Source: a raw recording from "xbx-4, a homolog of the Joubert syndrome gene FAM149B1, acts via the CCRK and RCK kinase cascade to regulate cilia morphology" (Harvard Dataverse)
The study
The authors film GFP-tagged XBX-4, the worm homolog of the Joubert syndrome protein FAM149B1, in sensory cilia of live wild-type and dyf-18 mutant worms. DYF-18 is the worm's CCRK kinase. The collection also holds kymographs and particle velocity measurements.

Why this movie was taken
It is one of many recordings made to examine XBX-4 movement in amphid, phasmid and AWA cilia. All deposited recordings are included, also those the authors filed as not moving or discarded, so movement should not be assumed. This one shows the tail of a dyf-18 mutant at the phasmid cilia. Grey is XBX-4::GFP, expressed from the xbx-4 promoter (promoter and tag order inferred from the file name); dendrites and tissue autofluorescence may also appear. Single plane, one channel, 251 frames 0.301 s apart, 0 to 75.2 s; 512 x 512 px, 0.133 µm per pixel. No stimulus is recorded; age, immobilisation and body orientation are unknown. Light smoothing, fixed contrast with gamma 0.5, no bleach correction; the brightest spots may clip. The stack was probably motion-aligned, so shifting black edges and whole-image jumps or rotations can be artefacts.

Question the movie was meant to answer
Where is XBX-4::GFP in the phasmid cilia of a dyf-18 mutant, and does any of it move along them?

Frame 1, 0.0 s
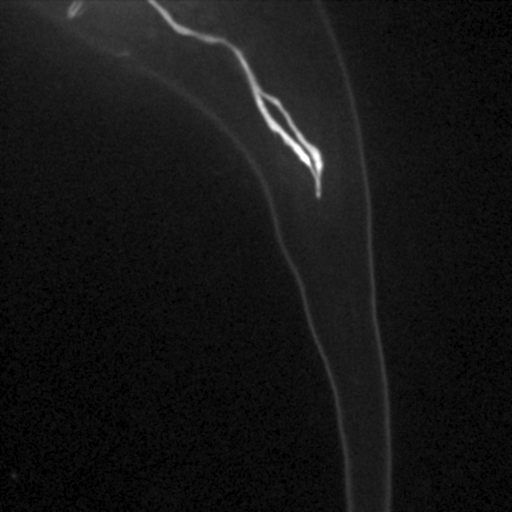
The phasmids are paired chemosensory organs in the worm's tail. On each side, the neurons PHA and PHB send dendrites backward, and each dendrite ends in a cilium that enters a channel formed by sheath and socket glia. In other work, kinesin-2 motors carry IFT trains from the ciliary base to the tip and dynein returns them, delivering building material. CCRK kinases such as DYF-18 help set cilium length and control IFT, largely through the MAK-type kinase DYF-5. This recording asks whether XBX-4 still enters cilia and travels along them without DYF-18.

Here two dendrites, probably PHA and PHB of one side, run together toward the tapering tail and separate before their endings converge. XBX-4::GFP fills the dendrites and is strongest in their swollen distal ends, probably the ciliary bases or adjoining proximal cilia. Beyond them, dimmer, thin processes merge into a stem, likely the two cilia bundled in the channel, extending about 4–5 µm past the swellings. XBX-4 therefore appears able to enter the mutant cilia while most of it lies proximally. Without a base marker the boundary is provisional, and clipping hides detail in the swellings. One frame cannot show transport. The faint flanking lines are the body outline.

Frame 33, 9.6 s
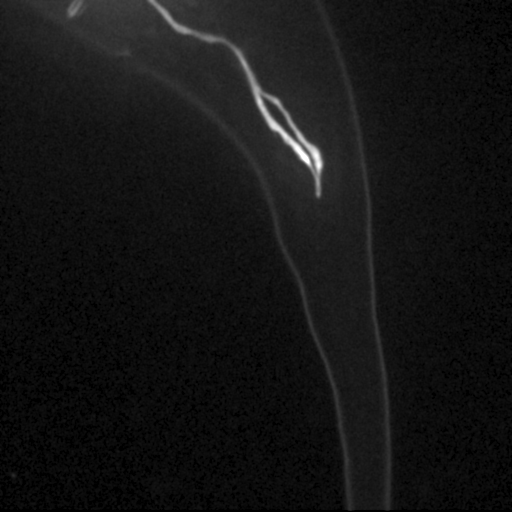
XBX-4 keeps the same distribution over these 10 s. The two swollen dendrite endings remain its main reservoir, and the thin, presumed ciliary stem beyond them keeps its length and its dimmer signal. No distinct XBX-4 particle can be followed out of the swellings or back from the tip. The small change in texture near the stem's end, slightly beaded at first and smoother now, is too weak to count as cargo arriving or leaving. The slight dimming of the dendrites fits photobleaching better than protein loss.

A steady pattern does not mean that XBX-4 is immobile. In other work, IFT trains in worm cilia travel at roughly 0.5–1.2 µm/s, so one could cross this short stem in about 4–10 s, and faint trains could be hidden by a diffuse or anchored XBX-4 pool. Balanced entry and exit would also look steady. So far the mutant cilia hold XBX-4, but its transport remains unproven.

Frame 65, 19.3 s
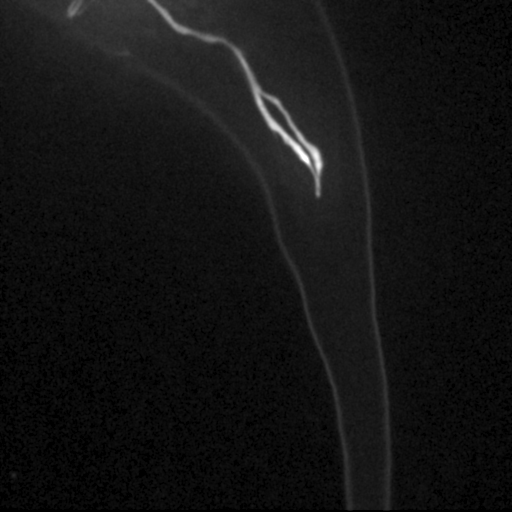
XBX-4 stays in a steady state in the mutant endings: both swollen dendrite ends keep their load, and the presumed ciliary stem neither lengthens nor fills further. The faint enrichment at the stem's far end is present in both frames and does not build up, so there is no sign of XBX-4 piling up there over these 10 s. In mammalian cells, loss of CCRK, the counterpart of DYF-18, disturbs IFT turnaround and lets IFT proteins accumulate at ciliary tips (PMC8500422). A slow build-up of that kind over hours of growth would not show here.

The lasting proximal excess probably reflects retention near the bases or limited entry into the cilia, although the larger volume of the swellings would also make them brighter. The dendrites and swellings dim together, as bleaching would predict, without a matching gain in the stem. No XBX-4 particle can be followed along the stem at the speed of an IFT train. Single molecules or very faint trains could still be buried in the steady signal, so transport remains unresolved.

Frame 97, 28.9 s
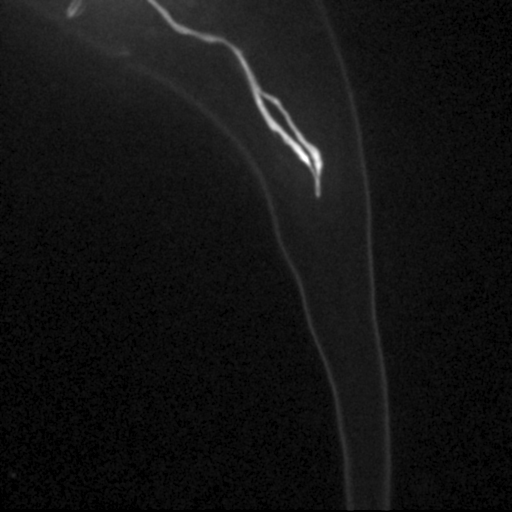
XBX-4 again holds its steady distribution in the mutant endings: the two swollen dendrite ends keep most of it, and the presumed ciliary stem beyond them keeps its length and weaker signal. The faint enrichment at the stem's far end persists without growing, and no XBX-4 particle can be followed in either direction.

The thickenings along the more heavily loaded dendrite also stay in place. They are therefore probably local widenings filled with XBX-4, or sites where it is held, rather than packets of cargo travelling to the cilium. The smooth signal between them suggests a largely dispersed dendritic pool, which could supply the ciliary base by diffusion.

Dendrites and swellings dim slightly further together, still most simply explained by bleaching. Nearly 29 s of stable distribution argues against large net redistribution, but not against balanced exchange or trains too faint to stand out from the steady stem signal.

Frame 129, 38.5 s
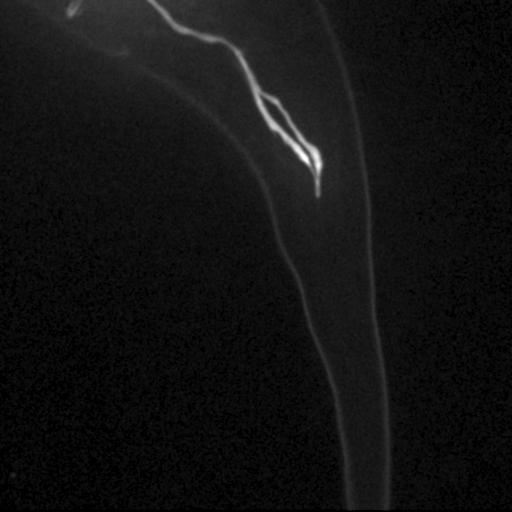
XBX-4 keeps the same overall distribution in the mutant endings, with most of it in the swollen dendrite ends and a weaker signal in a stem of constant length. Within the stem, however, XBX-4 may be shifting slowly outward. A shallow local enrichment, under a tenth above the surrounding signal, lies in the near half of the stem at about 30 s and its crest is about 0.5 µm farther from the swellings by 38.5 s. That is well below the usual speed of IFT trains, and so small a change could still come from a slow focus drift, so it is only a hint of transport.

A freely diffusing protein of ordinary size would probably even out along a 4–5 µm stem within seconds, so a proximal excess lasting more than 38 s is unlikely to be a pool still spreading into the cilia. The larger volume of the swellings, XBX-4 binding there, or restricted passage at the ciliary base could each maintain it, and these frames cannot separate them. Because illumination bleaches the whole field, the gentle dimming does not measure exchange; local bleaching of the stem and its recovery would.

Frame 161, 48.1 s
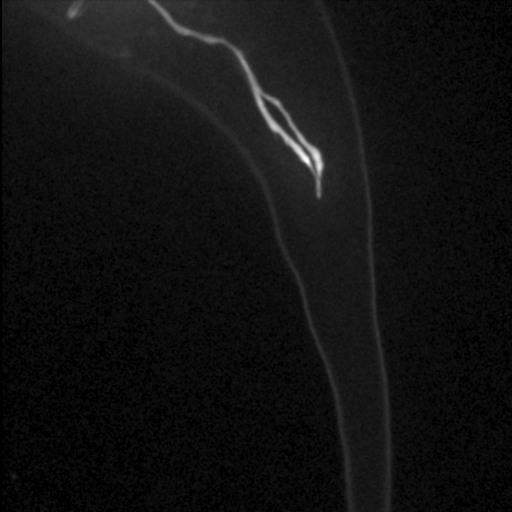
XBX-4 keeps its main pool in the swollen dendrite ends, while the shallow enrichment inside the presumed ciliary stem continues slowly toward the far end. Its crest advances roughly another half micrometre by about 48 s, near 0.1 µm/s. The endings and body outline also shift together, by under 0.2 µm, which is displacement of the whole tail or image and too small to account for the advance. This speed is far below that of most IFT trains, though kinesin-II alone moves at about 0.1 to 0.35 µm/s while crossing the transition zone (PMC11043347). Slow carriage of XBX-4, drift of a weakly bound pool or a gradual focus change could each produce it.

The stem's fixed end needs careful reading. In other work, wild-type phasmid cilia are about 8 µm long (PMC11043347), and loss of DYF-18 is reported to lengthen rod-like cilia rather than shorten them (PMC9391949). The visible 4–5 µm is therefore more likely the part that XBX-4 occupies, or the part in focus, than a complete short cilium. A membrane or axonemal marker would be needed to show where the cilium really ends.

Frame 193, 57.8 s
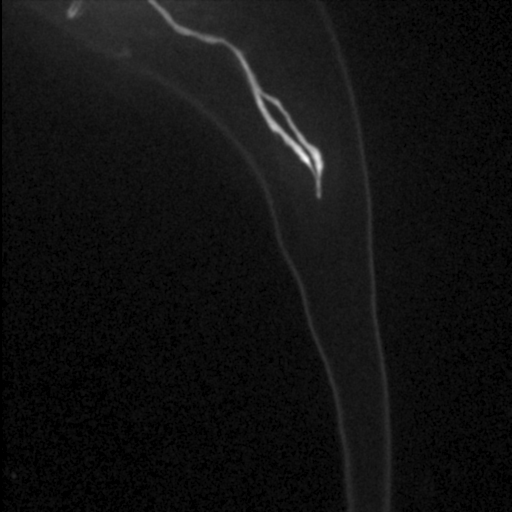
XBX-4's slow outward shift reaches the far end of the stem. The far end becomes about 10–15% brighter relative to the rest of the stem at 52–56 s, just as the travelling enrichment arrives, and falls back by about 59 s. From about 30 s the crest has covered roughly 2 µm in 24 s, 0.08–0.1 µm/s, always away from the swellings. It exceeds what fluctuation without a preferred direction would be expected to give, so a little XBX-4 probably does move slowly toward the tip without DYF-18. It is a single faint event, and a slow tilt of the tail through focus could imitate it. No faster movement and no return from the far end can be followed.

The bulk distribution is unaffected. Both swollen dendrite ends remain the main pool, and the stem keeps its length and dims broadly in step with the dendrites. Selective export would probably have emptied the stem while the swellings stayed bright, and continued net import would have filled it, so neither is supported. Whole-field bleaching of a retained or evenly exchanging pool still explains most of the change. Both endings dim alike, so the proximal excess is not peculiar to one of the two neurons.

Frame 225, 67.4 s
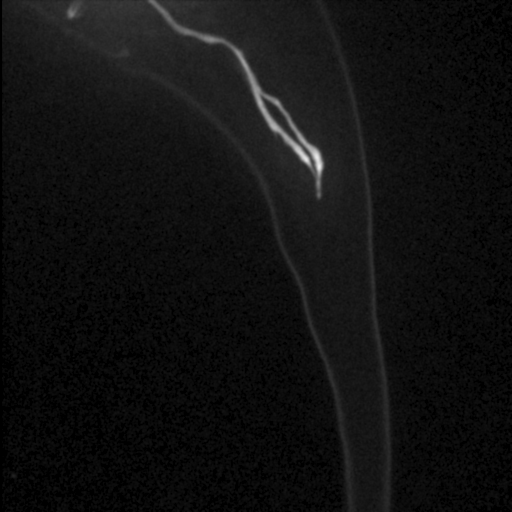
XBX-4 stays in the same overall distribution after 67 s: the swollen dendrite ends remain the main pool and the presumed ciliary stem ends at the same place. The main change is a sudden one. At about 63–64 s, in under a second, the more heavily loaded dendrite loses about a fifth of its signal just before its swelling, and the long swelling itself loses about a tenth. At the same moment the neighbouring compact swelling and the stem gain roughly a tenth.

Opposite steps in two separate neurons, simultaneous along several micrometres, are too fast and too widespread for XBX-4 to have moved from one place to the other. The tail has most likely tilted slightly, taking one dendrite out of focus and bringing the other in. The difference in dimming between the two endings is therefore not evidence for selective XBX-4 loss from PHA or PHB.

The far-end spot looks a little more distinct because the stem just before it has become fainter, not because the spot has brightened, so this is not a fresh arrival of XBX-4. No further outward or returning movement can be followed along the stem.

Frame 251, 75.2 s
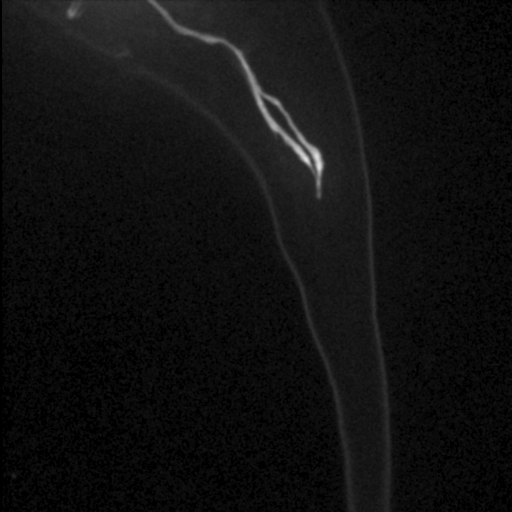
XBX-4 ends the recording in the same overall distribution in the mutant endings: the two swollen dendrite ends hold most of it, and the presumed ciliary stem stops at the same place. The far-end spot blends back into the stem, so XBX-4 that gathers there is not held in a growing pool. No new movement can be followed in these last seconds.

Over 75 s, XBX-4 appears to be present in the phasmid cilia without DYF-18, mostly proximally, with no lasting net import, export or distal build-up. Retention near the bases, restricted entry or the swellings' larger volume could each maintain this, while bleaching explains the slow shared dimming. Against that steady background, the one movement followed was the slow outward shift between about 30 and 55 s. A regular series of trains at usual IFT speeds, each adding a tenth or more to the stem signal, would have stood out, so such strong traffic is unlikely. Fainter or rarer trains remain possible. Without matched wild-type cilia, this movie alone cannot assign the pattern to DYF-18 loss.

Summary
PHA and PHB are tail chemosensory neurons whose dendrites each end in a cilium. In other work, kinesin-2 and dynein move IFT trains along such cilia, and DYF-18 helps regulate cilium length and IFT. In this dyf-18 mutant, XBX-4::GFP fills two dendrites, probably PHA and PHB of one side. It is strongest in their swollen distal ends at 0.0 s and weaker in a 4–5 µm stem beyond, which is probably the bundled cilia.

That overall distribution holds to 75.2 s. The stem does not lengthen, fill or empty, and the dendritic thickenings stay in place. Signal falls by roughly a third to a half by about 60 s, most simply through bleaching. Between about 30 and 55 s a faint XBX-4 enrichment shifts outward along the stem at 0.08–0.1 µm/s, and the far end is briefly brighter at 52–56 s. At 63–64 s one dendrite dims abruptly while the neighbouring swelling and the stem brighten, most likely a small tilt through focus. A lasting proximal excess suggests retention near the ciliary bases, restricted entry, or simply larger volume there.

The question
The movie answers partly. On location it is fairly clear: XBX-4 is in the dendrites from 0.0 to 75.2 s, most strongly in the swollen endings, with less in the presumed cilia. The ciliary boundary remains provisional because no base or axoneme marker is present.

On movement, one slow outward shift of about 2 µm probably reflects XBX-4 moving toward the tip without DYF-18. It is a single faint event, stronger than undirected fluctuation should give, but a slow focus change is not excluded. No return movement was followed. Regular trains at 0.5–1.0 µm/s that each added a tenth or more to the stem signal would have been visible and were not; fainter or rarer ones could be missed. The pattern cannot be attributed to DYF-18 loss from this movie alone.

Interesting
1. The outward shift is much slower than ordinary IFT. A second dyf-18 recording from the same collection (150) shows clearer slow outward tracks, at about 0.1–0.2 µm/s, while the same analysis found none in two wild-type recordings with fainter cilia. XBX-4 may travel on slowed trains, or drift as a loosely bound pool. That something moves outward is fairly likely, its mechanism is a guess. Imaging XBX-4 with an IFT marker in both genotypes would test it.

2. The XBX-4 stem ends at a constant place. Last detectable signal lies about 4–6 µm beyond the brightest swelling here and in two other dyf-18 recordings, but about 10–12 µm in two wild-type recordings, where a dim distal stretch carries on. Loss of DYF-18 is reported to lengthen rod-like cilia (PMC9391949), so XBX-4 may be missing from the distal part, or that part may be out of focus. The fixed end is clear, its cause is not, and the samples are few. Axonemal and membrane markers would separate these.

3. The two endings differ in shape: one dendrite carries fixed thickenings, a tiny side bump and a long swelling that stops short of the other's compact one. These could be local widenings, XBX-4 binding sites or abnormal dendrite shape. I am confident the shapes persist, but the meaning is a guess, and the unequal late dimming is best explained by focus. A membrane marker plus local photobleaching would distinguish volume from binding.

